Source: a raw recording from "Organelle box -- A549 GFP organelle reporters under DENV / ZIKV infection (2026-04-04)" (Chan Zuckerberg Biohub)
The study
Live A549 human lung adenocarcinoma cells, each well carrying one GFP-tagged organelle marker, were imaged in 3D every 6 h on a spinning-disk confocal: uninfected, with dengue virus or with Zika virus. The collection allows organelles and cell appearance to be compared across these conditions.

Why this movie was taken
It is one of 8 dengue fields with this marker, all from well A2; the Zika (A3) and uninfected (A1) fields come from one well each. Fields of one well may overlap and are not independent replicates. Left: GFP-tagged LAMP1, a lysosome marker, as a maximum projection that may not span the whole cell depth, shown with gamma 0.7 and fixed contrast; the brightest parts can saturate. Right: label-free phase reconstructed from brightfield, one plane of the same field. 0.352 µm per pixel. Five frames, at 0, 6, 12, 18 and 24 h after the first; filming began a few hours after virus was added (exact delay and dose not given). No channel reports which cells are infected. Cells can move, divide or detach unseen between frames. Bleaching, drift and focus are not corrected.

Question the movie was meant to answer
Do the LAMP1 signal, and the cells' shape, number and arrangement, change over 24 h in a dengue-treated well, and if so how?

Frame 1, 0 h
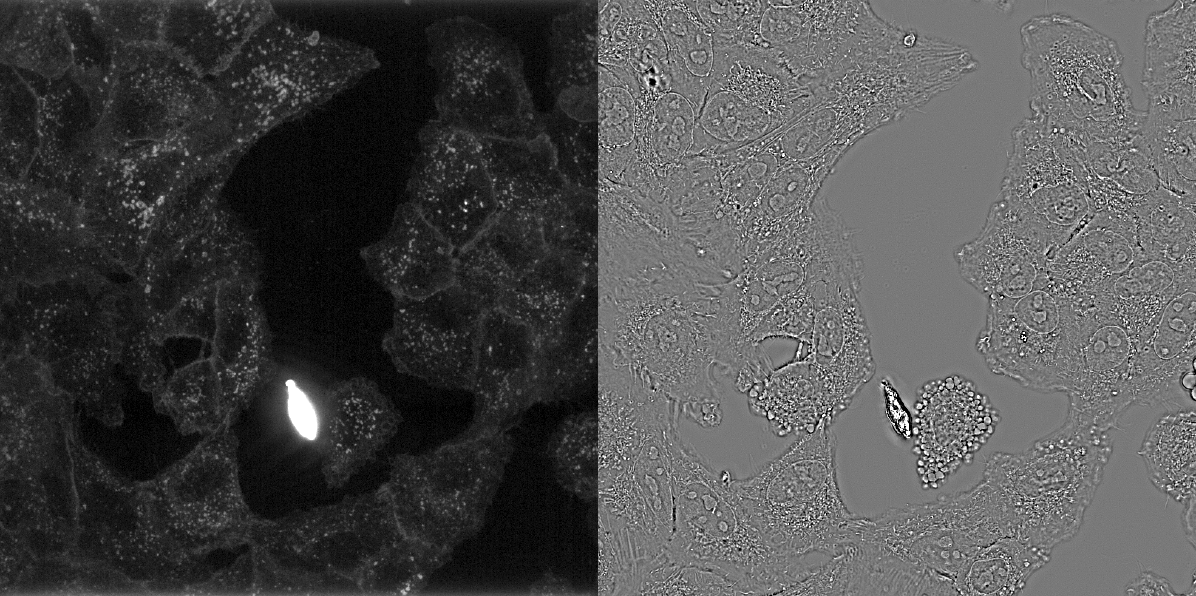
A549 cells are lung epithelial tumour cells that crawl as well as adhere, growing here as flat sheets around a cell-free gap. GFP-LAMP1 sits in the membrane of lysosomes and late endosomes, the acidic compartments that digest endocytosed and autophagic cargo; some LAMP1 also reaches the cell surface. In other work, dengue virus is taken up by endocytosis and fuses from acidified endosomes, then replicates on remodelled ER, with autophagy and lysosomes often altered. The experiment asks whether a day of exposure shifts this lysosomal pool or the cells' shape, number and arrangement.

At this first time point, already hours after virus addition, most cells look well spread, with clear nuclei and nucleoli. Their lysosomes are discrete puncta scattered through the cytoplasm, clustered in some cells, and faint LAMP1 along cell borders suggests a surface pool. Marker level varies from cell to cell, which need not reflect infection.

A small isolated cell in the gap is studded with round, beadlike profiles, probably blebs or vacuoles, some faintly outlined by LAMP1; it still holds punctate lysosomes. A few sheet-edge cells share this beading. It could be early stress, but infection cannot be assigned. The saturated spindle beside the cell is probably autofluorescent debris or a dead-cell remnant, not lysosomal signal.

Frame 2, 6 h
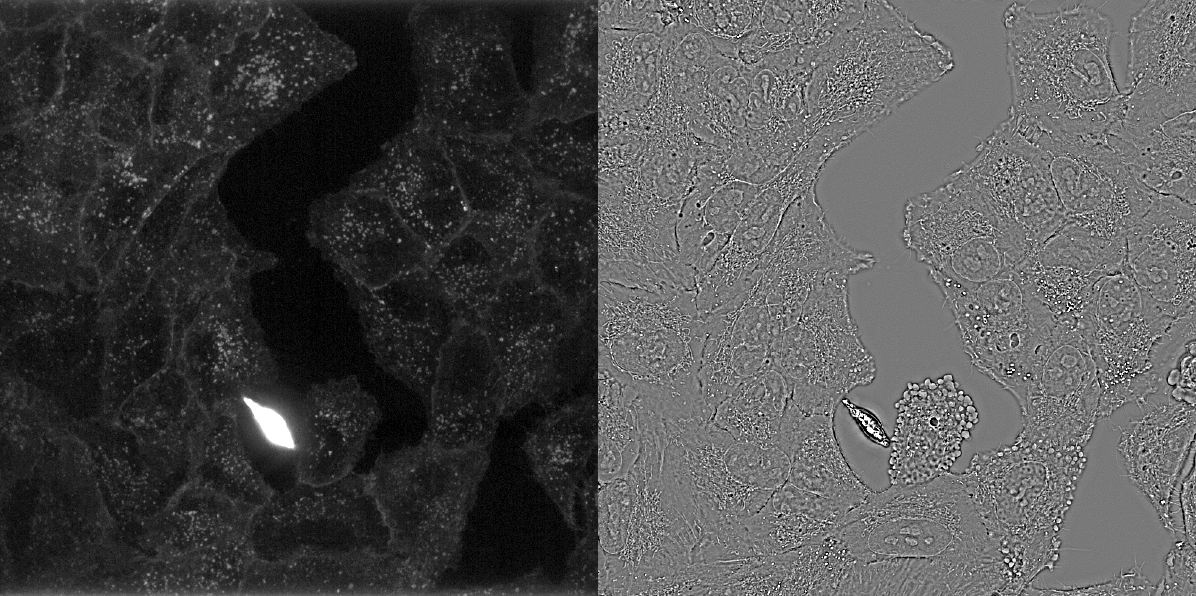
The sheets are still crawling and closing free space, so most cells keep working adhesion and motility; the cell-free area falls from about a fifth of the field to an eighth. The advance is one-sided. The sheet across from the small hole moves its free edge forward by roughly 20 µm at most, probably by lamellipodial spreading, and the cells below the beaded cell move up to it. The margin that held the hole hardly advances, apart from one narrow protrusion, and the upper passage stays about as wide. That hole and the larger pocket beside it have both closed, and faint LAMP1 lines mark where neighbouring cells now abut.

Lysosomes remain discrete puncta in most cells, with no clear field-wide loss, swelling or collapse. The isolated beaded cell stays spread and keeps its puncta, now mostly to one side, as it meets the cells below it. Beading is no longer obvious beside the closed hole but has become much stronger in the cell bordering the lower side gap. It comes and goes between cells, so it may be reversible stress rather than committed death.

The saturated spindle has moved about 11 µm and turned, yet keeps its size, roughly 21 by 8 µm. A rigid remnant nudged by its neighbours would do this; a very bright, possibly dying cell is not excluded.

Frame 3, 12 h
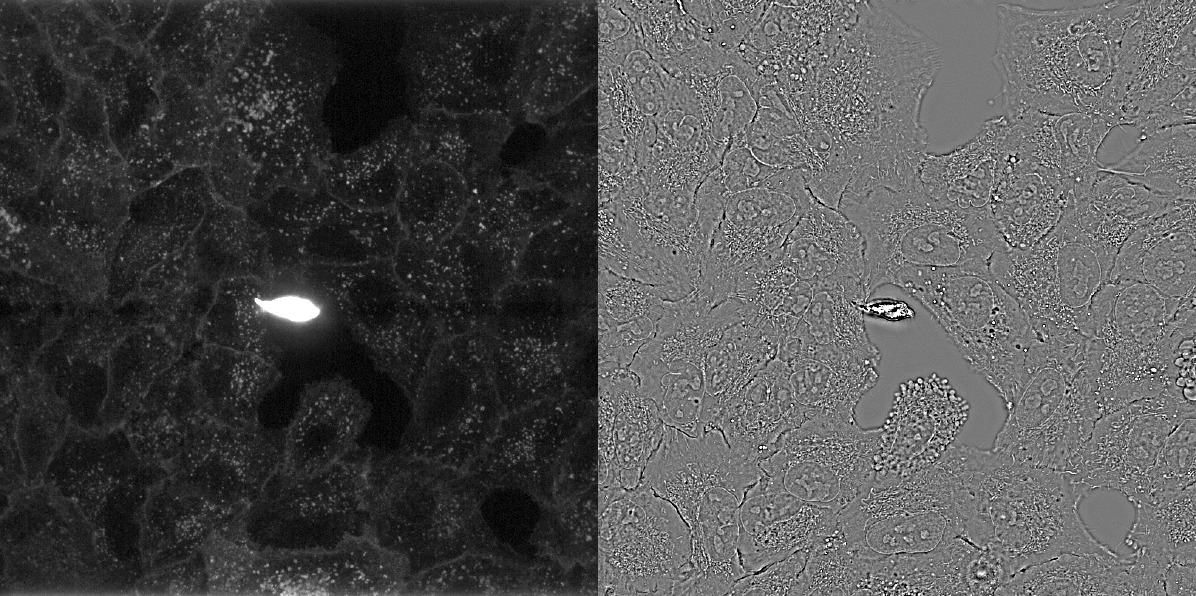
The two sheets have now met across the middle of the gap, turning one long channel into an upper remnant and a lower pocket around the beaded cell. A thin, smooth lamella fans from the left margin into the upper remnant, direct support for the crawling I inferred earlier, although division could also contribute. Faint LAMP1 lines outline the new contacts, consistent with a surface pool where membranes abut. The lower side gap has shrunk to a small hole, and its border cells have lost most of their beading, favouring reversible stress there. Closure is not uniform: a small opening now separates cells within the opposite sheet, and round vesicles have appeared inside cells of the left sheet, away from any free edge.

The beaded cell remains attached and beaded, its lysosomes now curving around the nucleus. Across the field, lysosomes stay punctate, with no general swelling or loss. Two cells stand out: the one extending the lamella keeps the loose group of coarse puncta it has held since the start, and a cell at the lower edge shows much brighter, coarser LAMP1 granules than its neighbours. These are single-cell differences, so there is no clear dengue-specific shift.

The spindle has travelled about 40 µm up to the junction and turned again at unchanged size. This suits a remnant carried by the closing sheets, though a compact motile cell remains possible.

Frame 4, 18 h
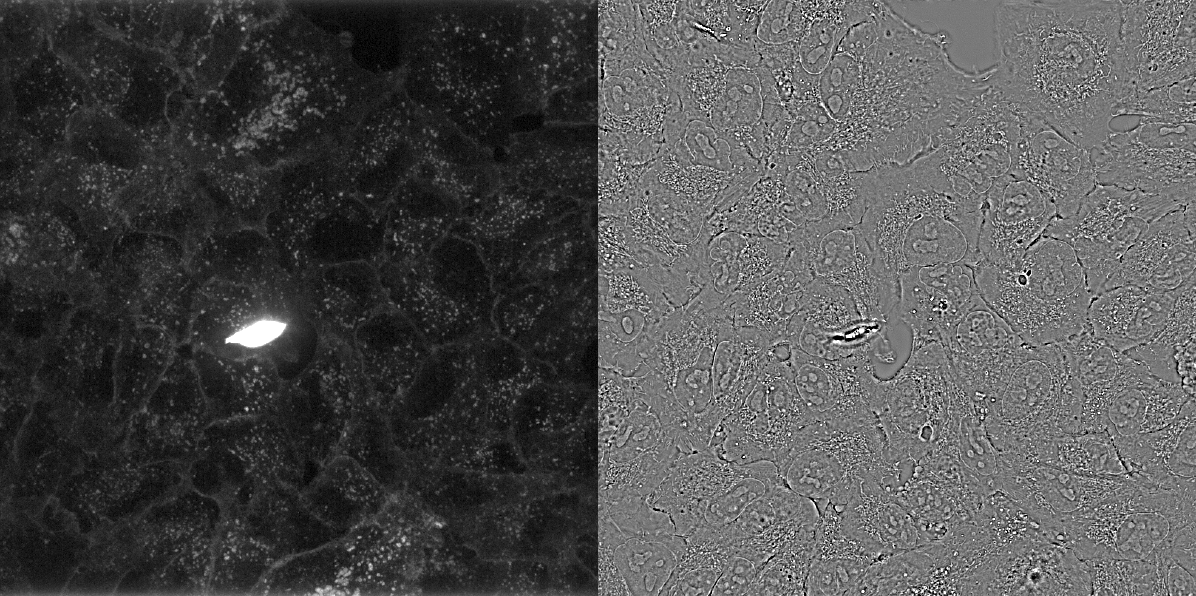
The A549 cells have nearly completed the monolayer, with only about 1% of the field still bare. Cells now fill most of the pocket, leaving a small crescent beside the spindle; the lower side hole is gone, a wedge of the upper gap remains, and the opening within the opposite sheet has narrowed to a slit. A tiny round clearing has appeared on the other side of the spindle. Broad, smooth lamellae near the wedge favour continued crawling and spreading, with unseen division a possible contributor. The cells still look flat, with clear nuclei and no widespread rounding or detachment.

The beaded cell can no longer be identified; flat cells with discrete lysosomes occupy its place. It may have smoothed out and joined them, or moved or detached between frames, so its recovery is unproven.

Lysosomes remain punctate in most cells. In the large cell beside the wedge, probably the one that extended the lamella, the loose group of coarse puncta has tightened into a dense band, perhaps from inward, dynein-driven transport, as happens in starved cells in other work (PMC5691037). The bright cell at the lower edge now extends further into view and still carries coarse granules. These are single-cell differences, not a field-wide or dengue-specific shift.

The spindle has moved back toward the left sheet and now lies over a flat cell's nucleus, its size unchanged, which favours a passive body resting on or in that cell.

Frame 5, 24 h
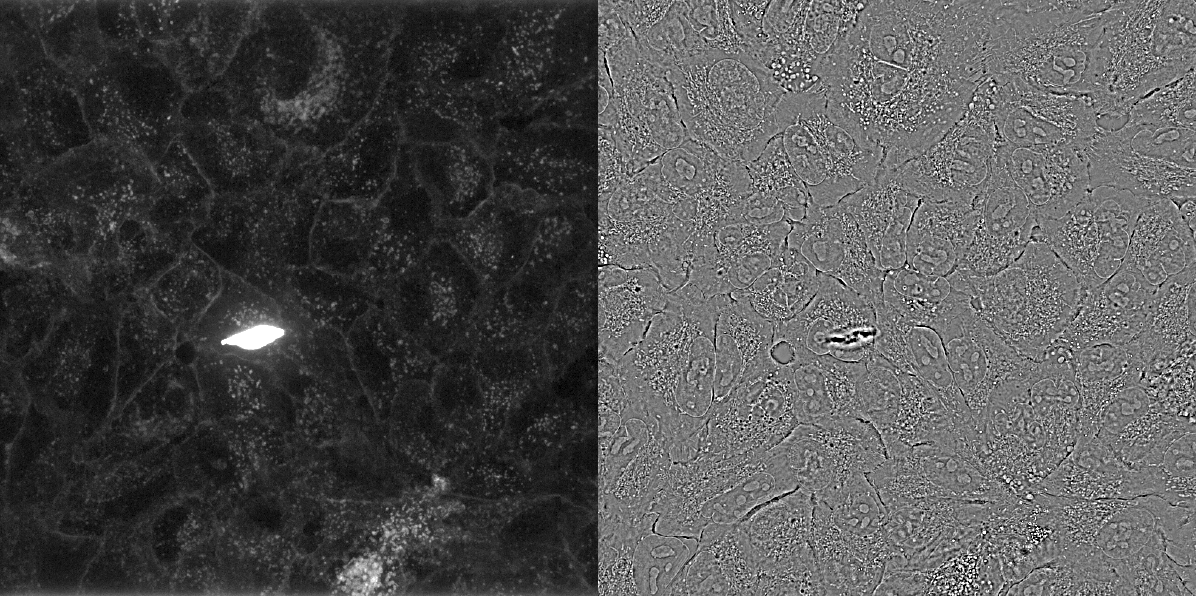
The A549 cells have all but completed the monolayer: the upper wedge and the crescent beside the spindle are filled, leaving a small slit in the opposite sheet and a round opening or vacuole near the spindle, about 8 µm across and slightly larger than before. Cells remain flat and attached, with clear nuclei and sharper LAMP1-lined contacts in places. They are also more numerous: roughly 60 nuclei can be made out, against about 35 at the start, more than the gain in covered area alone would give at the starting density. Crawling probably closed the last space, but division or cells entering the field must have added cells.

Lysosomes stay punctate. In the large upper cell, probably the one noted at 18 h, they now curve around the nucleus, consistent with continued perinuclear clustering. The bright lower-edge cell has a denser LAMP1 mass over coarse granules, and clusters of beadlike vesicles sit in several cells with no free edge, so local stress or vacuolation has not vanished. Neither can be tied to infection. Typical LAMP1 brightness elsewhere is steady, with no sign of general dimming.

The spindle has barely moved since its surroundings closed, and it still lies over a nucleus within a flat cell's outline, with puncta beside it. This favours a remnant carried on or inside a cell, without proving it.

Over 24 h the clear changes are gap closure and more cells in the field; neither can be credited to dengue from this field.

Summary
A549 cells adhere to the substrate and to each other and crawl into free space, while LAMP1-marked lysosomes and late endosomes digest cargo. At 0 h, two flat sheets flanked an open channel holding an isolated beaded cell, and about a fifth of the field was bare. By 6 h one sheet had advanced up to about 20 µm while the other margin mostly held, and a small hole and a pocket in that second sheet had closed. By 12 h the sheets had met across the middle, leaving an upper remnant, a lower pocket and a shrinking side hole. By 18 h about 1% was bare, and by 24 h the monolayer was nearly continuous. Thin lamellae at 12 and 18 h support crawling. Visible nuclei rose from roughly 35 to 60, so division or cells entering the field also contributed.

LAMP1 stayed mostly punctate, with faint lines at contacts suggesting some surface marker. The striking patterns were confined to single cells: a coarse lysosome group in a large upper cell, loose from 0 h, tightened by 18–24 h, and a lower-edge cell carried bright, coarse LAMP1 from 12 h. Most cells stayed attached, without widespread rounding.

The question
Partly. Arrangement and number clearly changed: separate sheets became a nearly gap-free layer (0, 12 and 24 h), cells at former free edges became bordered by neighbours, and nuclei rose by more than the gain in covered area, so packing increased. The count is approximate, and division cannot be separated from influx. LAMP1 showed no clear field-wide swelling, loss, dimming or redistribution.

Uninfected fields also filled their gaps over 24 h (two with phase, which overlap: about 30–35% bare to 4%), and beaded cells occurred there too, so neither marks dengue. LAMP1 puncta per cell area fell about a quarter to two-fifths in three uninfected fields and less, up to about a quarter, in this and two other dengue fields. With one well per condition, overlapping fields and different starting cell cover, this hint cannot be credited to virus; infected cells are unmarked.

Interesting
1. Beading came and went. It marked the isolated cell until 12 h, strengthened by 6 h in a cell at the lower side gap and faded there by 12 h as neighbours closed in. Contact is not the whole explanation: beadlike vesicles sat in fully surrounded cells from 12 h to 24 h, and a beaded cell in an uninfected field partly smoothed and re-beaded while still exposed. Moderately sure it is reversible, unsure of cause; some interior vesicles may be vacuoles rather than blebs. Minute-scale imaging with membrane dye, viability dye and a viral antigen stain, at several densities, would test this.

2. A loose group of coarse lysosomes in a large edge cell, present from 0 h, condensed by 18 h and formed an arc around the nucleus by 24 h, if it is the same cell. Inward transport as the cell stopped leading the edge, nutrient state (starvation gathers lysosomes by dynein in other cells, PMC5691037) or infection could explain it. The pattern is fairly clear, the cause unknown. Tracking, dynein inhibition and viral staining, compared with uninfected wells, could separate these.

3. The saturated spindle turned and travelled up to about 40 µm in 6 h during closure, keeping its size (about 21 by 8 µm), then barely moved between 18 and 24 h, lying over a flat cell's nucleus. It may be a rigid remnant pushed and then carried on or inside a cell; low to moderate confidence. Unlabelled cells, other emission bands, a nuclear dye and unsaturated z-stacks would test autofluorescence, cell identity and internalization.

